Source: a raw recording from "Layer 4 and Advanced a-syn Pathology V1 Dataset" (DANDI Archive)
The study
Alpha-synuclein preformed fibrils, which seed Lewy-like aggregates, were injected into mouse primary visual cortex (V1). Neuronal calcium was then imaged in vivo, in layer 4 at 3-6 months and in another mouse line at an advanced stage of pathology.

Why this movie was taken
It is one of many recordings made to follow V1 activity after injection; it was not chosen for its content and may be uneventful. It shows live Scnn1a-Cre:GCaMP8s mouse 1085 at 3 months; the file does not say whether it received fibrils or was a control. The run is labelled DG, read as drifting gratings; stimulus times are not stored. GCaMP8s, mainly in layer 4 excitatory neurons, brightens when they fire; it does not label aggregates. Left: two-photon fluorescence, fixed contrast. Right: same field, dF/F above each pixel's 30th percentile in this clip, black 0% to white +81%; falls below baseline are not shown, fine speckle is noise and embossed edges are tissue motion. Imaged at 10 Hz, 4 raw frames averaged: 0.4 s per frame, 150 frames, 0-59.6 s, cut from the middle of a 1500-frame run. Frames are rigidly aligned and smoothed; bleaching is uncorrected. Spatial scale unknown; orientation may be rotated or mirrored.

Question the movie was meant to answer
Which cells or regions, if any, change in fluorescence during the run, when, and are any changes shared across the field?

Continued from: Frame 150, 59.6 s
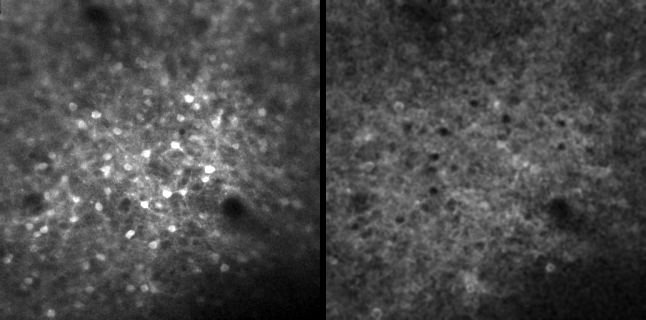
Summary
Layer 4 excitatory neurons receive thalamic and recurrent input; their spikes admit calcium, and GCaMP8s brightens until it is cleared. Over this minute the neuropil, the pooled dendrites and axons, rose and fell about every four seconds, while small groups of neurons fired within or just after its rises. A dozen or more somata were raised at 2.4 s against quiet neuropil. Two cells with processes joined a burst at 10.8-11.6 s and were co-active again near 31 s; the stronger of them also returned near 16, 19.2, 28, 43.2 and 47.2 s. One neuron stayed raised alone at 26.0 s, and a mid-field cluster was active around 32.4-33.2 s. Another cell fired at 36.8, 40.8, 44.0 and 48.8 s, most strongly at 44.0 s, then took about two seconds to fade. Near-total pauses came at 26.0, 34.4, 38.4 and 41.2-42.0 s. Neuropil rises, for example at 7.6, 11.6, 27.6, 35.2, 40.0, 43.2, 47.6 and 59.6 s, probably reflect pooled activity, perhaps driven by gratings or arousal.

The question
Largely answered. Individual somata clearly change: scattered cells at 2.4 and 51.2 s, one neuron at 26.0 s, a cluster at 33.2 s and one intense cell at 44.0-44.4 s. These are most convincing when whole bodies stay raised in quiet surroundings, and several are the same neurons returning. Changes are also shared: the whole field brightens and dims together. The large vessel and dim corner look spared but rise in proportion, so spatial pattern alone cannot separate pooled activity from a brightness change. The shared signal has a four-second period carrying about 31% of its variance, which sideways displacement lacks. Dark gaps at the peaks are mostly somata that brighten less than the neuropil; a focus shift is best supported near 52.4-52.8 s. Without stimulus times, treatment identity or an aggregate marker, the movie cannot show grating tuning or an alpha-synuclein effect.

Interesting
First, the shared signal is rhythmic at about 0.25 Hz, as repeated gratings could produce. A six-month recording of this mouse peaks at the same frequency (28% of variance), but another three-month run of this mouse and two other mice shown gratings have no dominant peak there, nor does a spontaneous run. In layer 2/3, neuropil follows gratings more reliably than somata and is coherent over at least 200 micrometres [PMC5519560]. Confidence that the rhythm is real is high, that gratings cause it moderate; stimulus times would settle it.

Second, soma firing and neuropil often separate: many somata are raised at 2.4 and 51.2 s with quiet neuropil, while neuropil rises at 7.6 s with few active somata. Neuropil may carry activity from cells outside the plane. Confidence is moderate; soma-targeted GCaMP with a separate axonal sensor and a calcium-insensitive fluorophore would test it.

Third, single neurons recur near multiples of four seconds: one at 36.8, 40.8, 44.0 and 48.8 s, another near 43.2, 47.2, 50.8 and 55.2 s, and a third at 4.8, 36.8 and 52.8 s. This suggests responses to repeated stimuli. Confidence is low to moderate; correlations across the full run, aligned to grating times, would test it.

